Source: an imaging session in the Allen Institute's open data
# The spout moves first: a motor cortex ensemble ignited by its own feedback

A brain-computer interface is meant to run in one direction. A neuron fires, a machine moves, and the animal gets its reward. In this mouse, much of the traffic ran the other way. A flicker in the measured light, mostly noise, would nudge a water spout one step forward. A quarter of a second later, a group of motor cortex neurons answered the nudge. The neuron that controlled the spout belonged to that group, so its answer often moved the spout again. About half the time the group went into full burst, and within three seconds the mouse was drinking.

The mouse won three quarters of its trials and showed no sign of improving. What changed, over seconds and over half an hour, was the circuit's readiness to ignite. All measurements below come from 20 cells in one session of one mouse.

## The circuit and the task

The upper layers of primary motor cortex sit between sensation and action. Their neurons excite one another, receive input from the thalamus and from touch cortex, and drive the deeper cells that send commands to the brainstem and spinal cord. Connecting one of them to a machine adds an artificial path out of this circuit. Anything the animal hears or feels of the machine is a path back in.

The mouse was a four-month-old female, head-fixed in a tube, whose cortical neurons carried the red calcium indicator jRGECO1a. Twenty hand-picked cells, about 125 µm deep at the top of layer 2/3, were imaged 19 times a second. Five were small enough to be dendrites or the edges of cells. The mouse had also been injected to label noradrenaline axons in green. The records do not name the colour that was read out, but the varied signals and mostly cell-sized outlines point to cortical neurons. Activity is given as the percentage rise in fluorescence over rest.

Each trial began with a tone and the spout withdrawn by 6 mm. Whenever the brightness of one chosen cell, the control neuron, passed a threshold, the spout advanced in steps of about 0.7 mm. Brighter signals made faster steps. If the spout completed nine steps within 10 seconds, a lick released water.

Two control neurons were tried. The first earned 3 rewards in 34 trials and was abandoned. The second earned 6 in 6, had its threshold raised slightly, and then earned 141 in 184 completed trials over 28 minutes. That long block is the subject here unless stated otherwise. The mouse's earlier training is not recorded.

## The control neuron fires with an ensemble

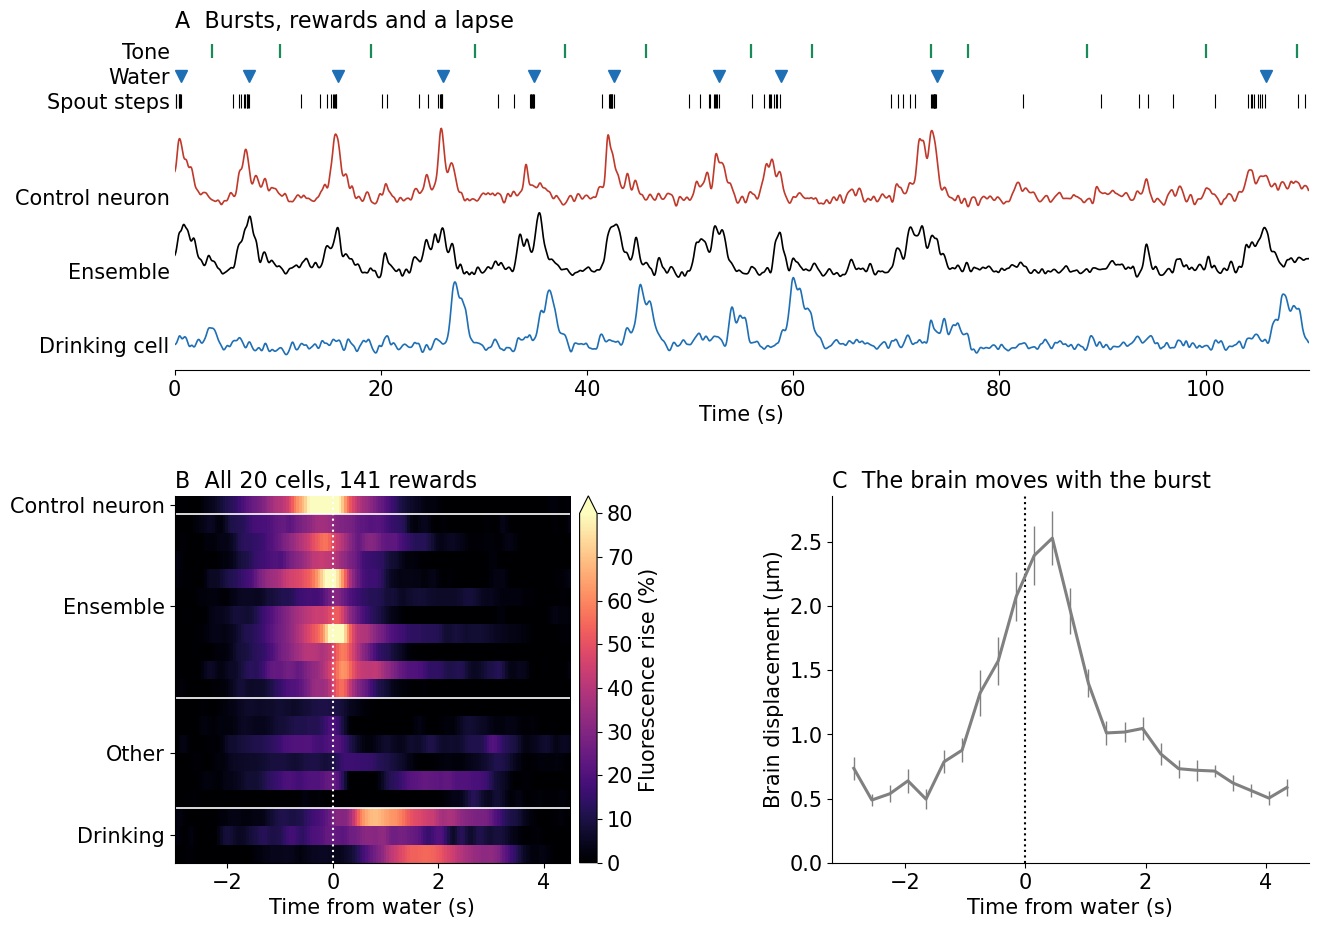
The control neuron seldom acted alone. Ten other cells rose and fell with it, with correlations of 0.41 to 0.65; I call them the ensemble. In the last second before water, the control neuron averaged 76% above baseline and these partners 18 to 62%. Eighteen of the 20 cells rose more than chance allows, although the weakest rises could be stray light from surrounding fibres.

The ensemble worked in distinct bursts, defined here as a rise of more than 30% in its average, not counting the control neuron. There were 156 bursts, and 139 of the 141 rewards fell inside one. A typical rewarded burst began 1.5 seconds before the water, peaked as it arrived, and lasted 2.6 seconds. The ensemble lost half its signal within about 0.6 seconds of the water, while the tongue was still licking seven times a second. It therefore belongs to getting the spout more than to drinking. That may include reaching with the tongue, which touched the spout before it arrived on 72% of wins.

The body probably took part. The brain shifted by a median of 2.2 µm around the moment of reward, against 0.4 µm in quiet periods, as it would if the mouse braced or reached. The shift did not create the signal. Similar displacements outside bursts came with a rise of only about 10% in the control neuron, and the neuron was still 72% above rest in bursts with less than 1 µm of displacement. A uniform glow cannot explain the bursts either, because two cells stayed nearly flat as they built.

The likely mechanism is shared drive for an action, perhaps readying the body and mouth for the approaching spout. If so, the interface was listening to one member of the group that carries that action.

## One step of the spout ignites the ensemble

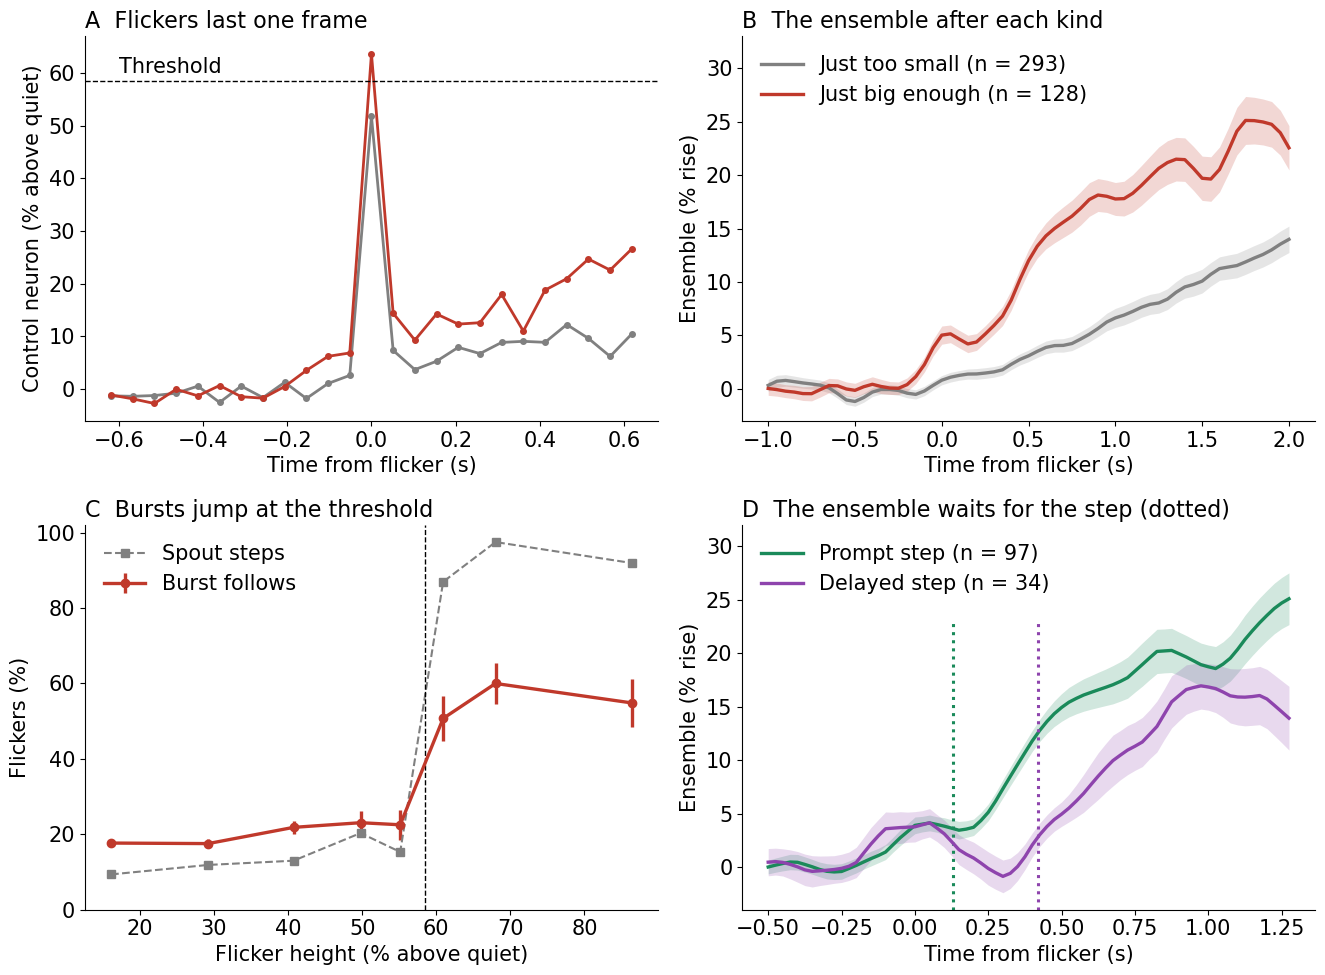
The control neuron's signal was noisy, and its threshold lay only about two standard deviations above its quiet level. While the ensemble was quiet, the signal crossed the threshold and produced a lone step, with none in the preceding second, about once every three seconds. Of 198 such steps, 164 came from a single bright frame. Noise alone would have supplied only about three of the nine steps needed to win.

These flickers were mostly not spikes. On average about four fifths of a flicker had vanished by the next frame, 51 milliseconds later. Real signals in jRGECO1a mouse lines take 110 to 180 milliseconds to fall by half (Dana and colleagues, 2018, PLoS One). Measurement noise was thus delivering small, nearly random stimuli to the mouse.

The circuit answered them. A burst began within 1.2 seconds of 54% of lone steps, against 16% of quiet moments at matching times in the trial. Seventeen of the 20 cells had brightened within half a second of the step, the control neuron by 23%. The ensemble was halfway up its first rise after 0.26 seconds. The brain did not shift appreciably until about 0.75 seconds, so the cells responded ahead of any large body movement, though a twitch of the face would have gone unseen.

The obvious objection is that a flicker could be the first sign of a burst already on its way, with the step a mere bystander. Three observations argue against this.

First, the ensemble's behaviour changed abruptly at the machine's threshold, a level with no biological meaning. Flickers just too small to move the spout were followed by a burst 23% of the time (67 of 293), counting cases where a later flicker moved it. Flickers just big enough were followed by one 54% of the time (69 of 128). On either side of the threshold, flicker size made little difference.

Second, the machine sometimes lagged, and the ensemble waited for it. When the step came 0.13 seconds after the flicker, the ensemble reached half height 0.34 seconds after the flicker. When the step came at 0.42 seconds, the ensemble reached half height at 0.62 seconds. A delay of about 0.3 seconds in the machine produced much the same delay in the cortex.

Third, the effect followed the wiring. Earlier in the session, when this same neuron was not connected to the spout, only 8 of its 90 comparable flickers led to a burst, about as many as chance would give. In that period, 6 of the 12 lone steps produced by the other control neuron did.

Because the control neuron is among the responders, each step invites another. A second step followed within 1.2 seconds in two thirds of cases, whereas only a third of quiet stretches of that length contained a step. In all, 101 of the 139 rewarded bursts began just after a lone step, about twice as many as coincidence would give. This is positive feedback, with part of the loop running through a motor outside the animal.

Steps were not the only way in. Twenty-two of the 156 bursts began without one, as did 12 of 21 under the first control neuron. The ensemble also had a head start of a few percent at the moment of the larger flickers, so some of them rode on real activity. The jump at the threshold was just as large without that head start.

How the step reaches the cortex is unknown. In the published version of this task, a pole on the spout lets the whiskers sense its approach (Daie and colleagues, 2026, bioRxiv preprint), and whisker touch cortex projects densely to whisker motor cortex (Yamashita and colleagues, 2018, Frontiers in Neuroanatomy). The sound of the motor would serve too. My guess is that the step has become a cue that water is coming, and that the burst is the mouse's response to that cue. A brief startle or jolt of arousal could contribute; no pupil or body video was available to tell.

## Early in each trial, the ensemble is hard to ignite

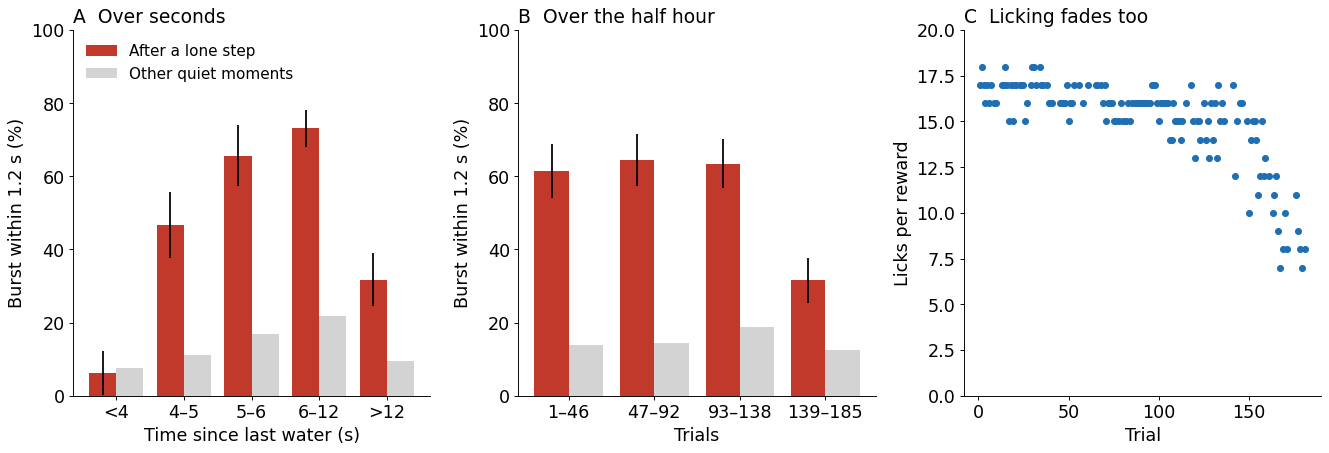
The tone, which is the official start signal, seldom set off a burst. One began within about a second of only 6 of the 141 tones that followed a reward. After a failed trial, the tone and the withdrawing spout lifted a quiet ensemble by about 6%, but led to a burst only 3 times in 32. The spout typically arrived more than five seconds into the trial.

Steps did no better than the tone at that stage. Within four seconds of the previous water, which means the first second of the new trial, lone steps ignited 1 burst in 16, and the ensemble showed almost no early response to them. The proportion rose to 47% at four to five seconds, 66% at five to six seconds, and 73% at six to twelve seconds. Spout distance does not explain this recovery. The first step of a trial, always taken from the same place, showed the same climb, from 1 of 16 to 27 of 39.

The ensemble was thus least responsive just when each new trial began. Swallowing, or adaptation after the previous burst, could hold it down, but neither seems to be required. In trials that followed a failure, with no recent water, lone steps ignited 1 burst in 18 during the first four seconds and 14 in 24 afterwards. My guess is that the tone and the withdrawing spout tell the mouse that water is still some way off, although after a failure it may also have been slow to re-engage.

Overall, readiness was only 32% once more than twelve seconds had passed without water. That group is biased, because long gaps select periods when the mouse was already unresponsive. Such lapses account for most failures. Thirty of the 43 failed trials contained no burst, and in another ten the deadline cut one short. A win followed 82% of wins but only 60% of failures.

## Over half an hour, ignition fades and the burst keeps its form

In published work on this task, the control neuron's activity roughly doubles within 40 trials while most neighbours change little (Daie and colleagues, 2026). Nothing like that happened in the long block, even in its first 40 trials. The neuron's average activity in the four quarters of the block was 19, 19, 19 and 15% above rest. Success ran at 78, 76, 87 and 65%, and winning trials became no faster.

The control neuron's activity just before water did edge up, from 74% on the first 35 rewards to 84% on the last 35, but the trend was within chance. Two partners grew more clearly within bursts, and one shrank. The overall pattern of strong and weak participants held steady, correlating at 0.94 between early and late bursts. A loop that pays from the first trial may leave little pressure to learn.

The clear change was a loss of ignition. Lone steps led to bursts 61, 64 and 63% of the time in the first three quarters of the trials, then 32% in the last. Steps kept coming at about their starting rate. The ensemble still registered them, with an early response of 12% against 14 to 16% before, but that response less often grew into a burst.

Licking faded over the same stretch, from about 17 licks in the two seconds or so after water on the first twenty rewards to 8.5 on the last ten. The control neuron's resting brightness was nearly unchanged, so fading fluorescence is not the cause. Waning thirst is the simplest reading, with fatigue as an alternative. Either way, news of the step still reached the cortex, perhaps a little weakened, and the mouse less often acted on it.

## The neuron that failed belonged to the same ensemble

The first control neuron, with its 3 rewards in 34 trials, might look like a cell the mouse could not command. It was in fact a core member of the ensemble. Its activity correlated with its successor's at 0.55 before the switch and 0.62 afterwards. It rose by 49% in strong bursts while it controlled the spout and by 44% once it no longer mattered. The pattern of participation across all 20 cells was already in place during the failed block, correlating at 0.88 with the later one.

Its connection to the machine was weaker in two ways. Its threshold stood further above the noise, so lone steps came once per 15 seconds of quiet instead of once per 3. Its smaller signal also had to climb a wider range, so an average burst pushed the spout only about one fifth as hard. The loop got fewer sparks and less amplification.

The neuron was not all that changed at the switch. Bursts became more frequent, from 3 a minute to nearly 6, and the cells were about a fifth brighter for an unrecorded reason. Replaying the recorded activity through a model of the spout gives the second neuron 12 to 21 rewards in those first 34 trials, depending on how brightness is matched. But the first neuron, with its old threshold, wins nearly 60% of replayed trials in the brighter long block. These are only estimates, since real steps would have changed the activity. They suggest that the jump from 9% to 77% success owed much to where the threshold sat relative to the signal, with no need for a new pattern.

## Other cells take over during drinking

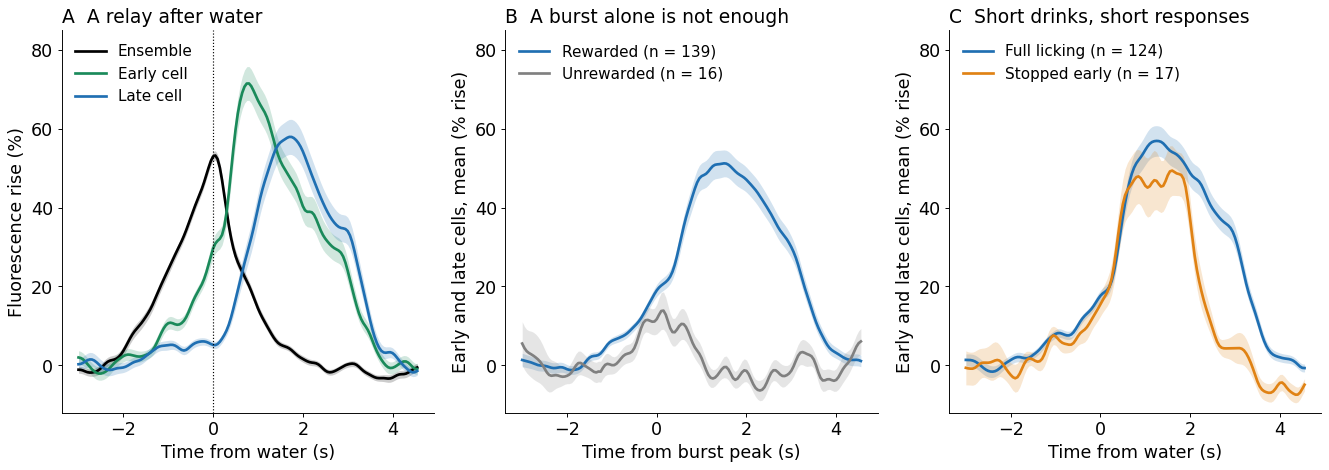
As the ensemble fell quiet, two cells took over in sequence. One peaked 0.8 seconds after the water, at about 70% above baseline. The other peaked at 1.7 seconds, at nearly 60%. A third, dim cell followed a weaker version of this course. One further cell joined both phases, rising with the burst, dipping as drinking began, and rising again.

A burst alone did not produce these responses, although the early cell rose somewhat during it. The two strong drinking cells each averaged 48% above baseline in the period after rewarded bursts and stayed at baseline after the few, smaller unrewarded ones. Equally small bursts that ended in water brought the full response. Both cells also ignored the first half second after a lone step.

The late cell tracked how long the mouse drank. On 17 rewards late in the session, licking stopped after about 1.2 seconds. The cell began its response normally but was back at 2% around the time the next trial started, against 39% after full bouts. Other late rewards with full bouts kept the long response, so time in the session is not the explanation. The early cell leaned the same way, but not reliably.

Neither cell was a simple lick counter. Over the first hundred rewards the mouse almost always made 15 to 17 licks, yet each cell's response ranged from nothing to a doubling of its brightness, unrelated to the count. Each responded detectably on about three quarters of rewards, and their fluctuations were partly shared, with a correlation of 0.38.

Reward-related activity is known in several cell types of mouse motor cortex (Lee and colleagues, 2022, eLife). My guess is that these two cells follow something that accompanies drinking and varies from drink to drink, such as posture or jaw movement. Water and sustained licking always came together here, so a signal for reward itself remains possible.

## What this circuit was doing

This patch of motor cortex cycled through waiting, a shared burst as the spout approached, and a handover to other cells during drinking. The passage from waiting to bursting was usually set off from outside, by a movement of the machine, and mostly once the trial was under way. Twenty hand-picked cells cannot show how widespread that arrangement is. They do suggest that this neuron ran the interface in good part by responding to it. A direct test would be to move the spout at random times, or to make its steps impossible to hear and feel. The first should summon bursts, and the second should cost the mouse many of its rewards.

